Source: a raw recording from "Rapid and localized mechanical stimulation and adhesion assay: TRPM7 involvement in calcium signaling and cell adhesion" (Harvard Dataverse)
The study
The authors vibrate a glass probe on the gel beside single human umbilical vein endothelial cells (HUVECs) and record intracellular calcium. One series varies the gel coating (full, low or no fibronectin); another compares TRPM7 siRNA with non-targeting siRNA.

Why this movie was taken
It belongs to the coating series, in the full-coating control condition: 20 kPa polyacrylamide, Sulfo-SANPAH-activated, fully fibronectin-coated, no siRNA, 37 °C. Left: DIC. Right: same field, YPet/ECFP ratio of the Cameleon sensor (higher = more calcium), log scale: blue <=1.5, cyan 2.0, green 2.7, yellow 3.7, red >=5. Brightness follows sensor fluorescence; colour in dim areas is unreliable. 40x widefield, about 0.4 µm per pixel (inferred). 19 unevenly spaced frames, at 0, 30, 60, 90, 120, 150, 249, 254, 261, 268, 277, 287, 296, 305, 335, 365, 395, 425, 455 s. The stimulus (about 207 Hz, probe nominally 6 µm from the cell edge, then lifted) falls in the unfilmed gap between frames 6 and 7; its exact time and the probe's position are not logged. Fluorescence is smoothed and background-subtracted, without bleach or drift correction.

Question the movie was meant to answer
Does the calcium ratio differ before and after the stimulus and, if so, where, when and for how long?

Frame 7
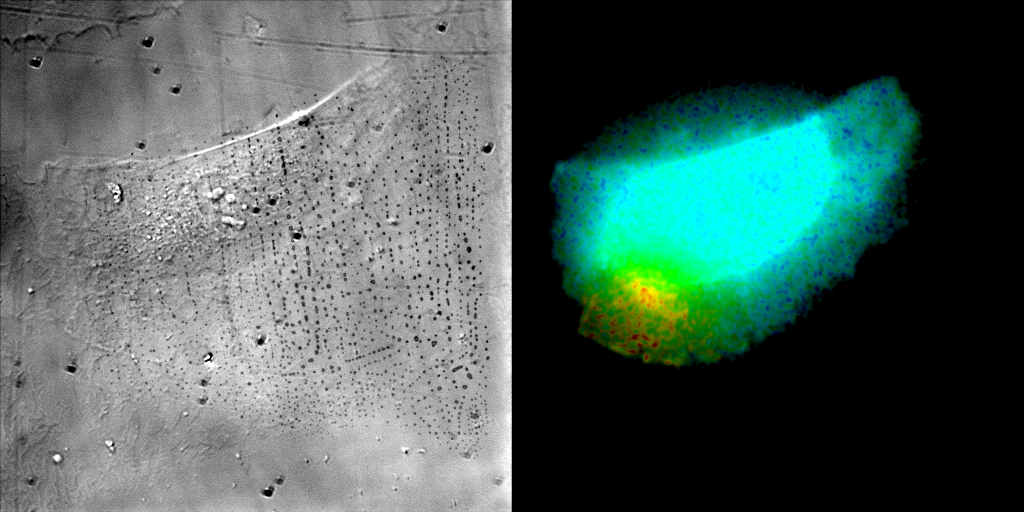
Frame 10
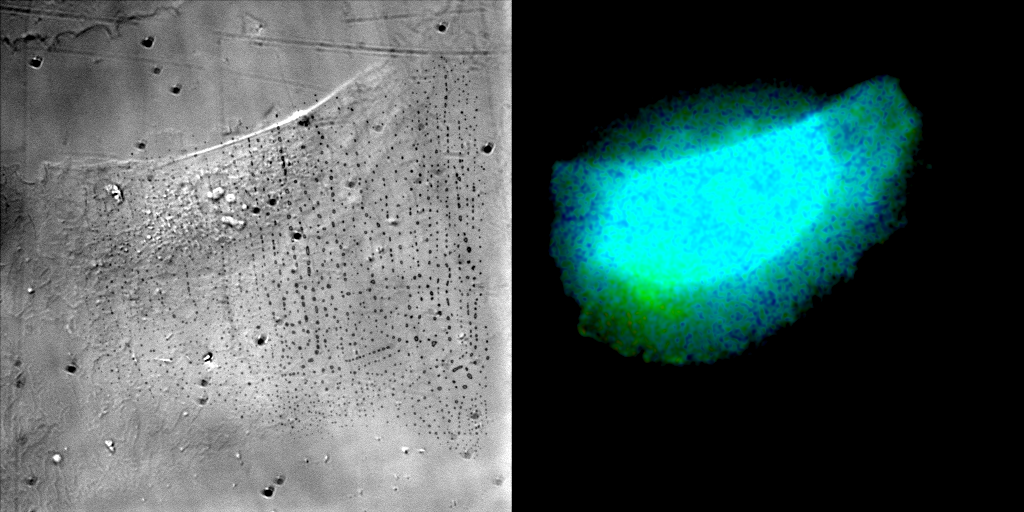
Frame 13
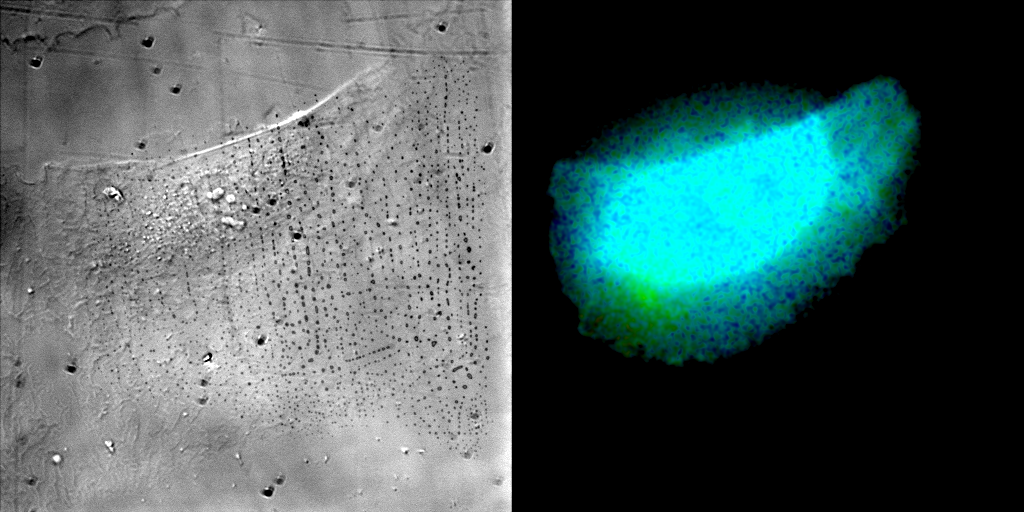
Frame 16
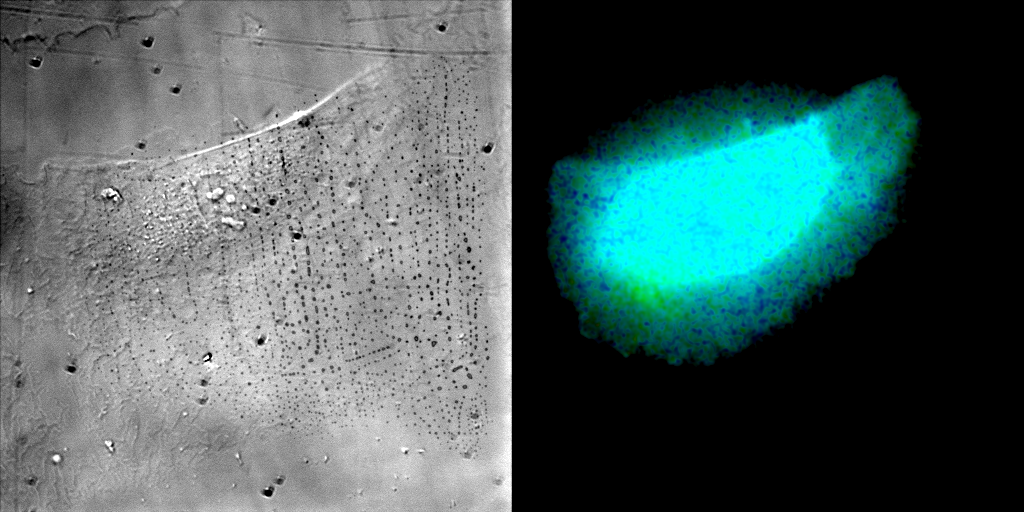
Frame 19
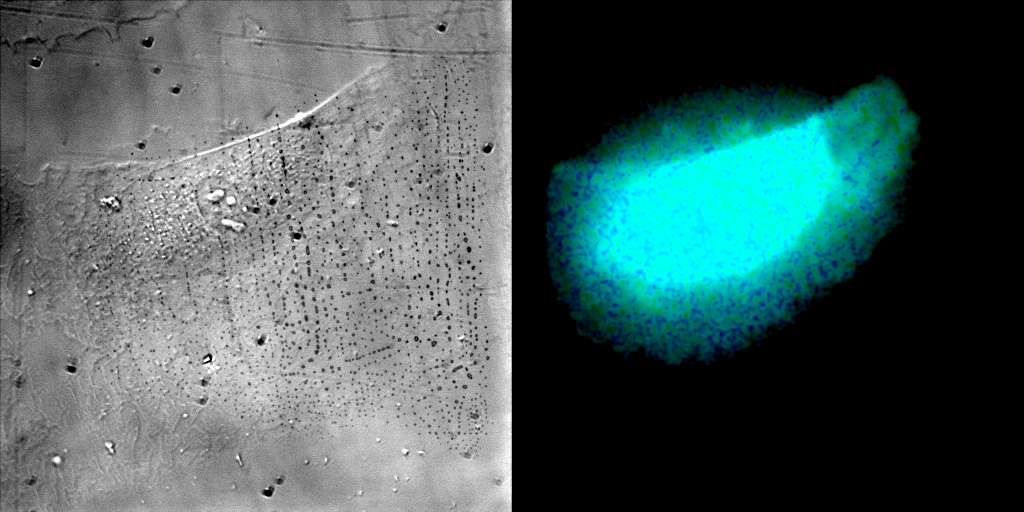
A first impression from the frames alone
A residual calcium patch lingers for over a minute at the body-periphery border. Frames: after the fast fall to about 2.5, the patch stays near 2.4 from 277 to 335 s on the acquisition schedule while its flanks sink to baseline. It drops to about 2.2 by 365 s and is nearly gone by 425 s. Established: diffusion and pumping should flatten a patch this small within tens of seconds unless something feeds it. Inference: a weak local source probably persists and then ends, such as store-operated entry at ER-plasma membrane contacts, mitochondrial release, slowly closing channels or a resealing leak. The border may be where organelle-rich cytoplasm meets thin lamella. The notes say two other coated cells recover within about 20-40 s, so this tail is unusually long in that comparison. The sensor is dim here, and sampling changes from 7-9 s to 30 s between frames 14 and 15, so the exact time course is less certain.

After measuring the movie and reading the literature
Calcium stays locally raised after a brief vibration
After a brief vibration beside a blood-vessel cell, most of the extra calcium near that edge faded within about 20 seconds, but a smaller raised zone stayed in place for over a minute before fading, as it did in 2 of the 4 responding cells examined, both filmed on the same day.

What feeds the tail is untested: no movie examined here includes a blocker, calcium removal or a dye, and raw channels are unavailable. That calcium lingers is seen.

In this cell the ratio near the stimulated edge fell from 3.57 to 2.47 within 19 s of imaging resuming, then stayed at 2.40-2.52 until 335 s against a baseline of 1.98, before reaching 2.04 at 455 s. This is about 20 times baseline scatter and a single exponential fits badly. Rechecking weakened 'plateau': across 16 regions the level drifted down, and the flat look depends partly on the 335 s frame.

Location needs correcting. The border lies beside the clip in display brightness. Against its own baseline the tail covers the sector from the cell edge to about 60 pixels inward, so no organelle boundary follows.

Among coated cells that responded, 2 of 4 had a clear tail beyond 100 s, both from one day and dish label; one had a weak tail to about 70 s and one recovered by 16 s. Low-adhesion cells, one of each kind, did not respond locally and test nothing about coating.

Could processing make it? Smoothing blurs position by a few pixels, and ratios decoded from colour are noisy in dim areas, but matched periphery elsewhere stayed flat and the same pipeline shows full recovery on 23 April. Wide-field projection mixes depths, so a source cannot be placed at the membrane. The unfilmed gap hides the onset.

Does it need a source? A spreading model with no source loses the zone much too fast at 5-40 um2/s but nearly keeps it at 1 um2/s. So the main cell alone does not prove continuing supply; pixel size is also inferred. The stronger evidence is C6, where the zone rose by 0.086 while the far region changed by 0.007. That is one event in one cell, on the first slow-sampled frame; the other three cells showed no such local jump.

Against my reading: C6's zone width varied, its brightness fell about 10% so both inferred channels sat below baseline, and main flanks kept a small rise. A resealing leak, store release or slow clearance remain open. Continued entry leads only because external calcium was needed in the same laboratory's earlier assay (PMC3203865), the nearest paper opened. It reports local responses; I found no late phase there, nor recovery times in the source. What is new is small: a measured local tail in 2 of 4 cells and one rebound. Next: time tails in every coated recording from raw channels, then remove external calcium after the peak with a membrane-impermeant dye present.

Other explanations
1. Small resealing membrane leak, about 20%. For: about 50% strain near the probe; the responding edge looks altered after the gap, by eye only; C6's zone brightness fell to 0.86-0.93 of baseline and was still 0.94 at the end, which could be lost sensor, thinning or bleaching. Against: main-cell brightness stayed 0.97-1.16; C6's rebound needs reopening.
2. Repeated local store release, about 15%. For: C6 rebound; delayed secondary rises at the far end of the 30 April cell. Against: main tail smooth at this sampling.
3. No source: very slow spread and local loss of clearance, about 20%. For: the tail declines slowly in most regions, and D = 1 um2/s nearly fits the main cell. Against: about 60% of the rise vanished in 19 s at the same place; it cannot give C6's rebound.
4. Sensor or display artefact, about 10%. For: rebound and the main cell's 335 s value both fall on the first slow-sampled frame; raw channels unavailable; in C6's tail both inferred channels sit below baseline. Against: at the switch only C6 jumped (+0.086; others +0.012, +0.011, -0.115), with inferred YPet up and ECFP down; same sensor recovered by +16 s on 23 April.

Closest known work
Nearest opened: PMC3203865, same lab, HUVEC, Cameleon, vibrated gel. Same: responses restricted to the probe side (20% of controls), external-calcium dependence, regional time courses. Differs: horizontal probe; no recovery time or late phase in the passages read. Left as new: only the measured local tail in 2 of 4 cells and the rebound in 1.
PMC4422584 (opened): source; local transient, peak only.
PMC4168753 (opened): osteoblasts, AFM; local elevations last as long as contact with about 2 s recovery; injury gives a global rise.
PMC6685976 (abstract opening only): traction-driven Piezo1 flickers; no external force.
PMC6060099 (abstract opening only): spatially restricted store-operated entry; agonist, not force.
PMC9527316 (abstract only): endothelial wound repair driven by calcium entering the wound.

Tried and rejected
A truly flat plateau: not robust; a slow decline in most regions. Fixed zone width as a general rule: not kept; C6's width varied 54-92 px between +22 and +160 s, so width is claimed for the main cell only. Border specificity: rejected. Rarity among coated cells: rejected. Opposite channel movement in every tail: not kept; in C6 inferred YPet was 0.90-0.99 from +32 s. Hue clipping: no clipped pixels in dim areas. DIC sharpness rose once at the stimulus gap and then held. Late patch in the low-fibronectin cell: none. The uncoated cell's slow rise was not used: clipped brightness and no local response. Edge-outline areas gave gain, mostly threshold brightness, so no retraction is claimed. All C6 fits poor. No search returned a reported tail like this after vibration.

